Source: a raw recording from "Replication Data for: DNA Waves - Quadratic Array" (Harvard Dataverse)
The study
The authors push solutions of purified, fluorescently stained DNA by pressure through a square array of fixed micropillars and film how the DNA is distributed as it flows. DNA length, concentration, buffer and pressure vary between recordings. There are no cells or enzymes.

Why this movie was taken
It is one condition of that collection, not chosen for what it shows, and may be uneventful. Phage lambda DNA (48.5 kbp), 400 ng/µL in 5x TE with beta-mercaptoethanol (inferred 3%), at a nominal 25 mbar; other recordings of this solution use 250, 750 and 1000 mbar. When pressure was switched on or off is unknown. Single-panel widefield fluorescence, 4x, mid-array (inferred). Grey is DNA-bound dye (YOYO-1 per the paper); brightness roughly follows local DNA amount and illumination. Pillars (about 18 µm pitch) and walls are dark. Flow direction is not recorded; single molecules are not resolved. About 4 µm/pixel (inferred). 450 frames, 42.1 ms apart, 50.54 to 69.44 s of a 120 s recording; pairs of raw frames averaged. Contrast is fixed within this movie (gamma 0.8), so brightness cannot be compared between movies.

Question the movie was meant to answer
At this low pressure, is the DNA fluorescence across the array uniform or uneven, and does it change over time?

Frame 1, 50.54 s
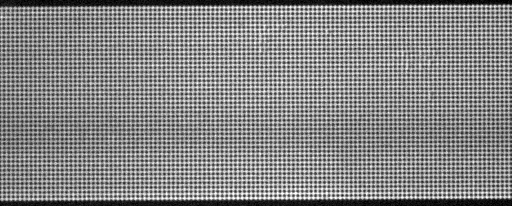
The system is a crowded solution of phage lambda DNA in the gaps of a fixed pillar array. Each 48.5 kbp molecule at rest is a loose coil roughly a micrometre across, far smaller than the 18 µm pitch. At 400 ng/µL, about four times the overlap concentration (PMC10893274), neighbouring coils interpenetrate, making the liquid viscoelastic. Pressure-driven flow shears and stretches the chains as they pass pillars, while thermal motion recoils them. If stretching outpaces relaxation, stored elastic stress can destabilise the flow, and in other work on DNA in square pillar arrays this redistributes DNA into waves (PMC10893274). Beta-mercaptoethanol limits photodamage to the stained DNA. The test here is whether 25 mbar is enough to drive such redistribution.

At present DNA fills every gap and the pillars exclude it, but not quite evenly. A faint DNA-poor lane, about 150 µm or eight pillar rows wide, runs the length of the array about two-thirds of the way from the upper to the lower wall. YOYO-1 signal there is roughly 10% below that in the upper half. The 1000 mbar recording, averaged over time, has the same dim left end and bright stretch along the lower wall, so these are probably illumination or fixed features, but it has no such lane, so the lane is probably a real DNA deficit. A few faint irregular patches in the upper half might be local DNA accumulation or array defects. No diagonal wave crosses the array. One frame cannot show whether the DNA is moving.

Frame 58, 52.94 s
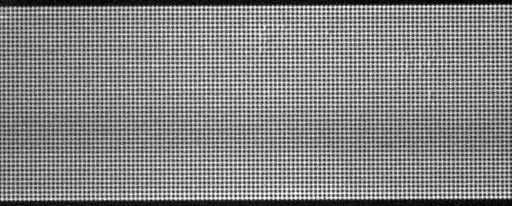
The DNA solution is flowing gently along the channel without forming waves. Very faint unevenness in the YOYO-1 signal, a few tenths of a percent and mostly buried in noise, travels from the dimmer end toward the other at roughly 65 µm/s, between three and four pillars per second. This drift is far too weak to see in single frames, and appears only when the frames are followed together along each row.

The DNA-poor lane runs along this direction, as material carried with the flow would, and keeps its place across the channel. Over these 2.4 s its upstream half brightens by about 0.4% and its downstream half by less, a small change but above the noise. The irregular patches in the upper half stay at the same pillars while the liquid moves past, which favours array defects or stuck DNA.

Passing a pillar about every 0.3 s leaves the chains little time to recoil. In closely related work lambda DNA at this concentration relaxes in about 1.4 s (PMC10893274), so some stretch probably persists from pillar to pillar, yet too little stress builds up to drive waves.

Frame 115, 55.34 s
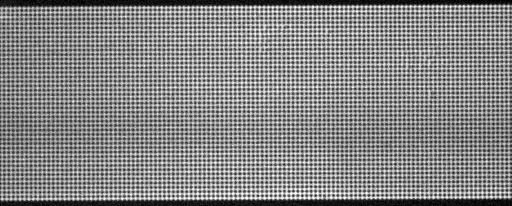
Flow keeps carrying the DNA along the rows at roughly 65 µm/s, and the DNA-poor lane is slowly filling. Since the movie began YOYO-1 signal in the lane has risen by about 0.8% in its upstream half and 0.3% in its downstream half, while the DNA-rich upper half has barely changed. No brighter or dimmer wave crosses the array.

Diffusion cannot be doing this. In dilute solution a lambda coil diffuses at roughly 0.5 µm²/s, and crowding slows it, so spreading across even one 18 µm pitch would take minutes and across the whole lane more than an hour. This also explains how a lane can survive a long journey through the array: neighbouring streams run side by side and hardly exchange DNA. The lane more probably fills because the solution now arriving from upstream is less depleted than the solution it replaces.

The irregular patches have now stayed at the same pillars for almost 5 s, further supporting fixed defects or stuck DNA. Chain stretching remains unmeasured.

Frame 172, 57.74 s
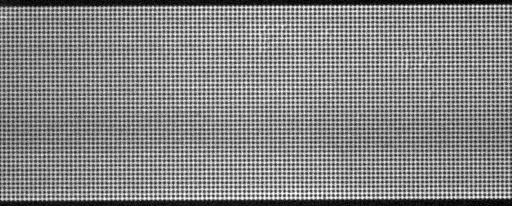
The DNA-poor lane continues to fill from its upstream end. Over the 7.2 s seen so far YOYO-1 signal in the lane has risen by about 1.3% in the upstream half but only 0.5% in the downstream half, as expected if fuller solution is being carried in by the flow. The strip between the lane and the lower wall has gained about 0.7%. The lane keeps its position and runs straight along the rows, so this is a change in what the flow delivers, not a wave.

Signal in the upper half shows no clear fall over the same time. Stained DNA is therefore not being visibly lost to bleaching, though fresh DNA carried in by the flow could mask a small loss.

In other work, an isolated lambda coil relaxes in roughly 0.1 s in water-like buffer, but overlap with neighbours slows this to about 1.4 s (PMC10893274). Since DNA moves from pillar to pillar in about 0.3 s, the chains probably keep some stretch at 25 mbar without sorting themselves into zones.

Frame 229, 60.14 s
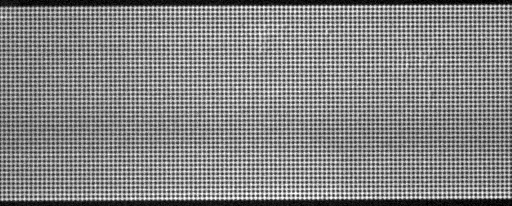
The DNA still flows along the rows at about 60 µm/s, and the DNA-poor lane still fills: its deficit has shrunk from about 10% to between 8% and 9% after 9.6 s, with the upstream half leading. No wave or newly depleted zone forms, and the irregular patches remain at the same pillars.

The flow speed lets the chains' situation be judged. Moving at about 60 µm/s, DNA meets a new pillar about every 0.3 s, several times faster than the roughly 1.4 s relaxation time reported for this concentration (PMC10893274). Relaxation time divided by transit time gives a Deborah number of about 5, so the flow is not so slow that the coils recover fully between pillars, and elastic stress is probably carried onward to some extent.

In other work with triangular pillars, instabilities began only at Deborah numbers of about 46 or more (PMC10603618). Geometry differs, so this is only a guide, but the absence of waves here probably reflects elastic stress below that kind of threshold.

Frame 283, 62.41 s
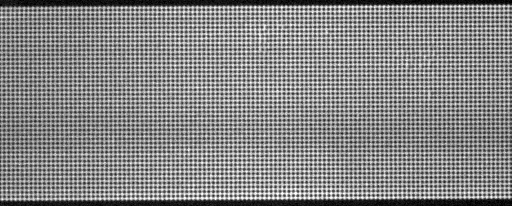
The DNA-poor lane keeps filling while the solution flows past the pillars at roughly 65 µm/s. Since the start YOYO-1 signal in its upstream half has risen by about 2% and in its downstream half by about 1%, and over these 2.3 s the upper half hardly changes. No dense band forms or crosses the array.

The irregular patches offer a small local test, because DNA is moving past them. The patches keep their places and show no lasting growth, and no obvious brighter or dimmer tail runs downstream from them. A clump of stuck DNA that was catching passing chains should gradually brighten, so steady capture looks unlikely, although a clump that formed earlier and stopped growing would look the same. The other mid-array recordings show the patches at the same places, so they belong to the device. Damaged or missing pillars, where solution fills space a pillar would normally exclude, fit at least as well.

Such irregularities should disturb flow locally and could, in principle, seed uneven stretching of the chains. The absence of an obvious tail suggests that any disturbance here is too weak to sort DNA into zones at this flow speed.

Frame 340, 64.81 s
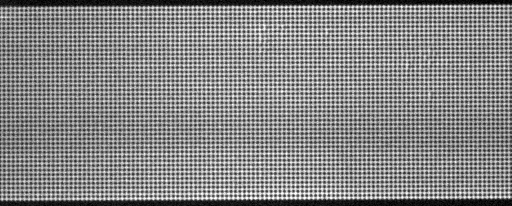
The DNA-poor lane is still losing contrast, now over its whole length. Its deficit is about 8% after 14.3 s, and in this interval the downstream half brightens almost as clearly as the upstream half, as it should once fuller solution carried at about 65 µm/s has had time to reach it. The faint unevenness along the rows also keeps moving in the flow direction, so part of the apparent flicker is DNA passing through.

In other work on overlapping polymers, flow can amplify small chance differences in concentration: unevenly stretched chains pull on their neighbours and draw polymer into denser zones, while relaxation and osmotic pressure even it out. Here the one clear difference, the lane, weakens instead of growing, so such amplification is not winning at this flow rate. Diffusion is far too slow to even the lane out, so it is probably being replaced by the solution that follows. This window cannot exclude slower growth or rare waves.

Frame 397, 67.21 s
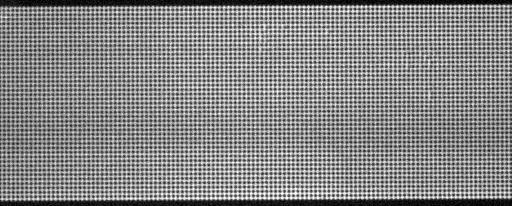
The flow continues at roughly 65 µm/s and the DNA-poor lane fills further, with YOYO-1 signal in its upstream half now about 3% and in its downstream half about 1.6% above the start. No wave forms near the right end or elsewhere, and the patches remain at the same pillars after 16.7 s.

The side walls offer another check. In other work, stretched chains in flow can drift across streamlines, often away from walls, leaving a DNA-poor layer. No dim margin develops along either wall here, so any such drift is weak, slow, or confined to a layer too thin to resolve. The lane lies well inside the channel, so it is not a wall layer. In related arrays, stripes along the flow at low speed were attributed to uneven sample concentration together with focusing of DNA in the inlet channels (PMC10893274), and this lane probably has a similar upstream origin. Widefield signal sums DNA through the channel depth, so redistribution between floor and roof could go unseen.

The movie therefore supports gentle, side-by-side flow of slightly unequal streams, without waves.

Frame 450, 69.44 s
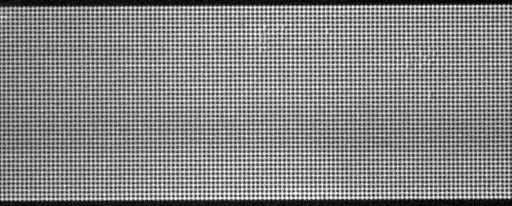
The DNA solution ends the movie more even than it began. The DNA-poor lane is still there, but its deficit has fallen from about 10% to 7% over 18.9 s, and by now its downstream half is gaining signal as fast as its upstream half. The solution still flows along the rows at roughly 70 µm/s, and no dense band or wave has formed. The irregular patches and the dimmer left end have held their places throughout, so neither behaves like DNA carried by the flow.

For this window, the answer is that DNA is nearly but not fully uniform across the array, and changes slowly. Solution arriving from upstream probably carries less contrast between streams than the solution it replaces, as might happen after a change of pressure or sample. The flow would need about 30 s to cross the field, so the exchange is probably not complete yet.

The chains probably stay partly stretched from pillar to pillar, because they meet pillars faster than they relax, yet elastic stress stays too low to sort DNA into waves. That remains a guess, because chain stretching is not visible. Waves recurring at intervals longer than this window could also have been missed.

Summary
Overlapping lambda DNA coils make this solution viscoelastic. Flow past pillars shears and stretches the chains, while thermal motion recoils them. In other work, elastic stress that outlasts the passage between pillars can gather DNA into waves (PMC10893274). Diffusion would need minutes to even out DNA across one 18 µm pitch, so streams of different concentration can travel side by side for a long way.

The solution is flowing here: very faint unevenness in YOYO-1 signal moves along the rows, away from the dimmer end, at about 65 µm/s, or three to four pillars per second. No waves formed from 50.54 to 69.44 s. One faint DNA-poor lane, about 150 µm wide, ran along the flow about two-thirds of the way across the channel. Its deficit shrank from about 10% to 7%, beginning upstream, probably because less depleted solution replaced it. DNA meets pillars about every 0.3 s, faster than the 1.4 s relaxation time reported for this concentration (PMC10893274), so chains probably stay partly stretched, but with too little elastic stress to make waves.

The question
DNA fluorescence is nearly uniform but not fully so, and it changes slowly. The lane is present at 50.54 s and weaker at 60.14 and 69.44 s. Its upstream half gains about 3.5% and its downstream half about 2%, while the upper half of the channel stays within about 0.5%. The dimmer left end, the bright stretch along the lower wall and the irregular patches do not change, and appear in the other mid-array recordings too, so they are illumination or device features.

The movie answers clearly against waves during these 18.9 s. The same field at 1000 mbar is crossed by strong diagonal waves, with local signal varying about 15% over time against well under 1% here, and at 250 mbar variation is intermediate at about 2%. This supports low pressure as the reason for the evenness, although each pressure is represented by a single recording. Rare waves, and differences through the channel depth, could still be missed.

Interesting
First, a DNA-poor lane survives along the array and fills from upstream. It may come from uneven supply or focusing at the inlet, as suggested for stripes in related arrays (PMC10893274), or be left from earlier conditions. I am confident that it is real and fading, but unsure of its origin. Filming the inlet and array together after a pressure step would test this.

Second, DNA apparently passes pillars several times faster than it relaxes without making waves. The Deborah number is about 5, and with triangular pillars instabilities began near 46 or above (PMC10603618). Confidence in the speed is good, to within about 15%, but moderate for the comparison, because geometry differs and unevenness need not move exactly with the liquid. Tracer particles and small pressure steps would locate the threshold.

Third, the irregular patches stay at the same pillars without visible growth or obvious tails although DNA flows past. They could be damaged pillars or stuck DNA that no longer captures chains. I am confident they are fixed, but unsure of their nature. High-magnification imaging before loading, then after a DNA-free rinse, would separate these.

